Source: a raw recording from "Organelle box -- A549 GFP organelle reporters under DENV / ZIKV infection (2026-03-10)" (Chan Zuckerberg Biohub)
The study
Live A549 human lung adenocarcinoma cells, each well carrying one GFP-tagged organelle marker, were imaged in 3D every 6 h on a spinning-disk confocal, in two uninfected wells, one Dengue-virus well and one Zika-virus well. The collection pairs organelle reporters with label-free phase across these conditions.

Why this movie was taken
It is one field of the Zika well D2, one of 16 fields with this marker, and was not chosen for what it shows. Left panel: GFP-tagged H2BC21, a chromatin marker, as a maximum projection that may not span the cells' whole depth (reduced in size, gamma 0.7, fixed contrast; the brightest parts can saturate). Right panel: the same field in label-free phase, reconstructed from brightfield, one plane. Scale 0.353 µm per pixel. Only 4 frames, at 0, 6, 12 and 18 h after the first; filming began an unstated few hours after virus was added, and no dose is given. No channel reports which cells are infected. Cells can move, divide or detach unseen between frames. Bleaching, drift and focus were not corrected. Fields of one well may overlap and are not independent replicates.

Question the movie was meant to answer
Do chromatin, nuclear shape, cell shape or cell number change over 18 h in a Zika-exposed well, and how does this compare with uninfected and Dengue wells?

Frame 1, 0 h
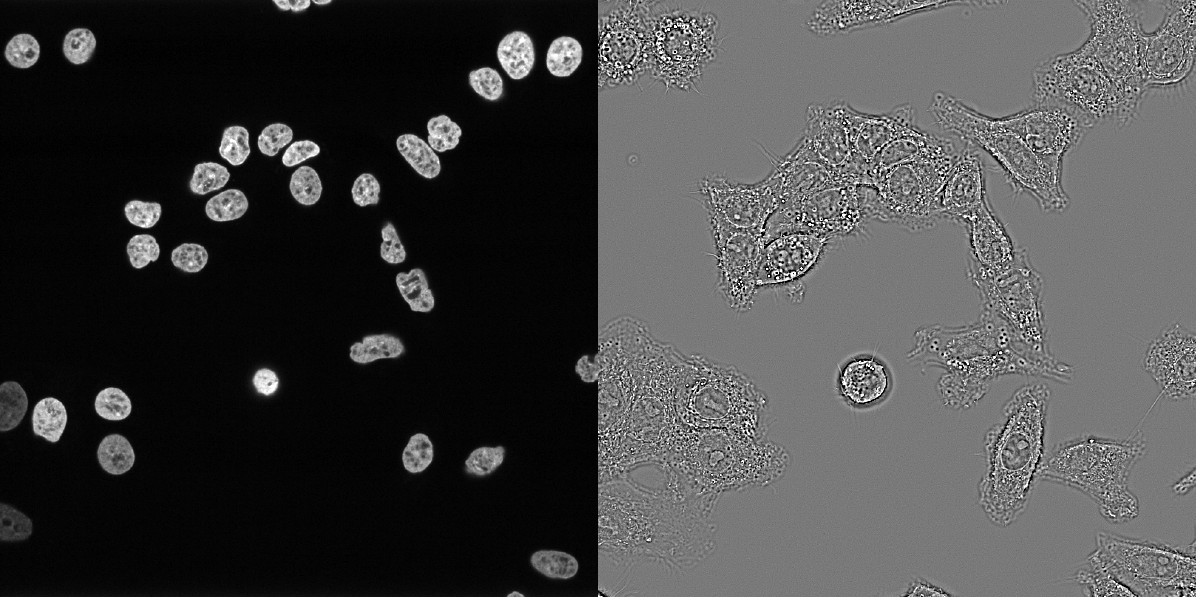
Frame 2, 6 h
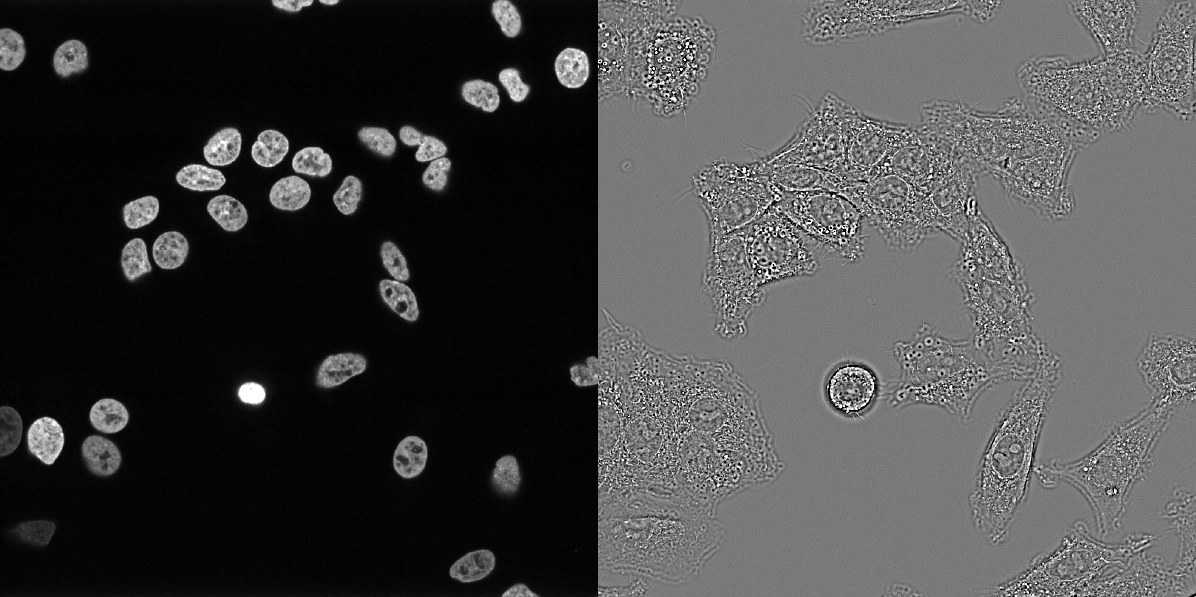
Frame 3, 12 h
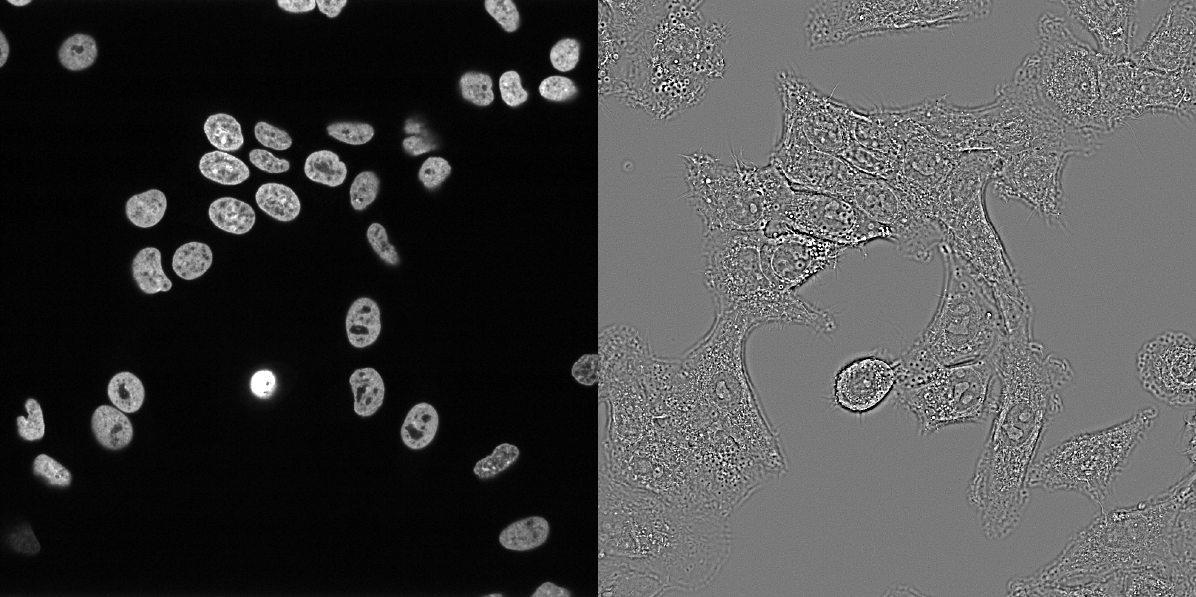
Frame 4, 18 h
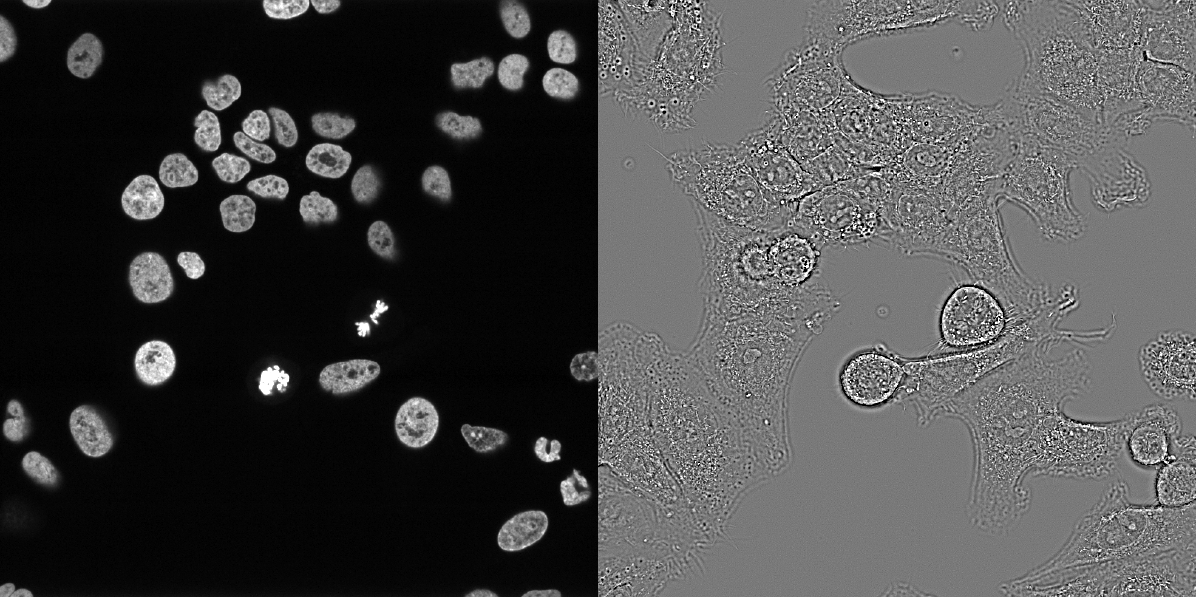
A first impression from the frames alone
A cell that stays round for at least 18 h grows, then resolves its smooth H2B mass into chromosome-sized clumps. Seen: the cell is round in all four frames and almost stationary while its neighbours crawl. It enlarges from about 16 to 19 µm by 12 h and keeps an unblebbed outline. Its smooth nucleus, with small dark holes, becomes a cluster of separate bright clumps at 18 h. Known: ordinary mitosis lasts about an hour and apoptotic cells usually shrink or bleb, while A549 cells can proliferate without firm anchorage. Inference: a poorly attached cell probably progressed through interphase without spreading and has just entered mitosis. Late nuclear fragmentation remains possible, as does a cell that failed to exit an earlier mitosis and re-formed a nucleus while still round. Nothing ties it to Zika, and an uninfected field also holds a persistently round cell.

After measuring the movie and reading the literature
Lone round cell may reach mitosis without spreading
One lung-cancer cell looked round at all four time points over 18 hours, got bigger, and ended with clumped chromatin that may mean it was starting to divide, but early death cannot be excluded and the one comparable round cell, in an uninfected well, did not do this.

The decisive tests cannot be run here: the film ends before any division or death, and there is no mitotic, caspase or infection marker. The one shape test that could be run came out against a typical mitotic figure. The claim concerns one cell.

Seen: in a field of mostly flat A549 cells, one cell is round at 0 and 6 h and slightly teardrop-shaped, touching a neighbour, at 12 and 18 h. Its phase diameter rises from 15.9 to 19.1 µm. Its nucleus has one smooth outline with dark, nucleolus-like holes through 12 h, then a lobed, nodular mass at 18 h (solidity 0.97 to 0.90). That change holds at all five thresholds tried, though the mass never splits into separate components. The cell is not unusually stationary: its drift-corrected steps are 2.8, 3.1 and 3.9 µm, against neighbour medians of 4.5, 3.8 and 3.5.

Integrated H2B does not fall, but values from 6 h are floors because of saturation, and only the first of three steps stands out from neighbours. Saturation and projection also exaggerate smoothness at 6-12 h and can merge nodules at 18 h. They do not by themselves produce the new lobed outline.

Inferred, about 60%: a viable, weakly attached cell spent part of interphase round and was entering mitosis at 18 h. Its interphase-like start, unblebbed body and final size, close to two mitotic cells (19.4 and 19.3 µm), support this; two others measured 18.2 and 22.4 µm, so size is not specific. Against it, the chromatin is more compact than seven clear mitotic figures at every threshold, and at most thresholds resembles two condensed bodies of uncertain nature. Early nuclear fragmentation therefore stays a serious rival, at about 22%.

Across six movies I found two persistently round cells by eye. The other is uninfected and multinucleate, enlarged from 17.8 to 19.9 µm, and did not enter mitosis. So one of two round cells shows the sequel, enlargement alone does not indicate cycle progress, and nothing points to Zika. An automatic detector was too insensitive to establish absence.

The record has no paper. The nearest work opened is PMC6702736, where transformed fibroblasts go through the cycle or divide in suspension; PMC3741384 shows S phase and mitosis in suspension, and PMC10165398 shows interphase rounding. What is left as new is small: one unforced A549 cell, among spread neighbours, that may do the same. Filming at 5-10 min intervals with unsaturated stacks and both markers would decide.

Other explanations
1. Early apoptotic or other death-related chromatin condensation and fragmentation at 18 h, about 22%. For: compact nodular mass, outside the range of the clear mitotic figures. Against: no shrinkage or blebbing. No verified apoptotic cell was available as a positive control.

2. Failed earlier mitosis, nucleus re-formed while round, then a second mitosis, about 8%. For: round from the first frame. Against, weakly: a single unlobed nucleus at 0 h.

3. Spreading and re-rounding between frames, or replacement by another cell, about 7%. 6 h is long enough; small steps at a site empty at 0 and 6 h argue against it.

4. Long mitotic arrest hidden by saturation at 6-12 h, about 3%. Against: smooth edge and dark holes.

Zika as cause: untested. No infection channel, and the only other persistently round cell is uninfected.

Imaging artefact: display saturation and maximum projection can make the 6 and 12 h nuclei look smoother and merge nodules at 18 h, and they make H2B totals lower bounds. They cannot by themselves explain the lobed outline at 18 h or the round phase body. Four frames taken 6 h apart can make intermittent rounding look continuous.

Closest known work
Nearest: PMC6702736 (opened, passages). Detached fibroblasts filmed about 25 h in suspension: SV40LT cells stay bi-lobular and each nucleus divides again at 24-25 h; Ras cells divide in suspension. Same: cycle progress and mitosis without spreading. Different: engineered fibroblasts, mitotic shake-off, non-adherent medium. Left as new: only that one unforced A549 cell may do this among spread neighbours.

PMC3741384 (opened, passages): GD25 cells enter S phase in suspension (>80% EdU positive in 16 h) and pass successive mitoses with delayed cytokinesis. Same principle; forced suspension, other cell type.

PMC10165398 (opened, passages): interphase cells round after partial loss of adhesion, leaving retraction fibres, and stay viable in suspension. About rounding after enzymatic detachment, not cycle progress.

PMC5180086 (not opened; abstract): ZIKV-related mitosis abnormalities and death in human neural progenitors; different cell type.

PMC8798040 (not opened; abstract): HeLa volume growth over the cycle.

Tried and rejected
H2B gain as proof of S phase: rejected; pixels saturate from 6 h, neighbour ratios span 0.54-2.38, and only 1 of 3 steps stands out. Enlargement as proof of cycle progress: rejected; the non-mitotic uninfected1_9 round cell also enlarged while its box-integrated H2B fell 641 to 434, with bleaching uncorrected and early saturation possible. Low motility: not supported. Chromatin solidity as proof of mitosis: failed; the cell lies outside seven clear mitotic figures. Phase threshold segmentation: failed at 12 and 18 h, replaced by radial dark-ring diameter. Automatic round-cell detection: too insensitive. The diffuse GFP haze declines gradually and gave no independent sharp cell edge in the radial profile. Searches for A549-specific work found nothing closer; openly licensed titles and abstracts only.

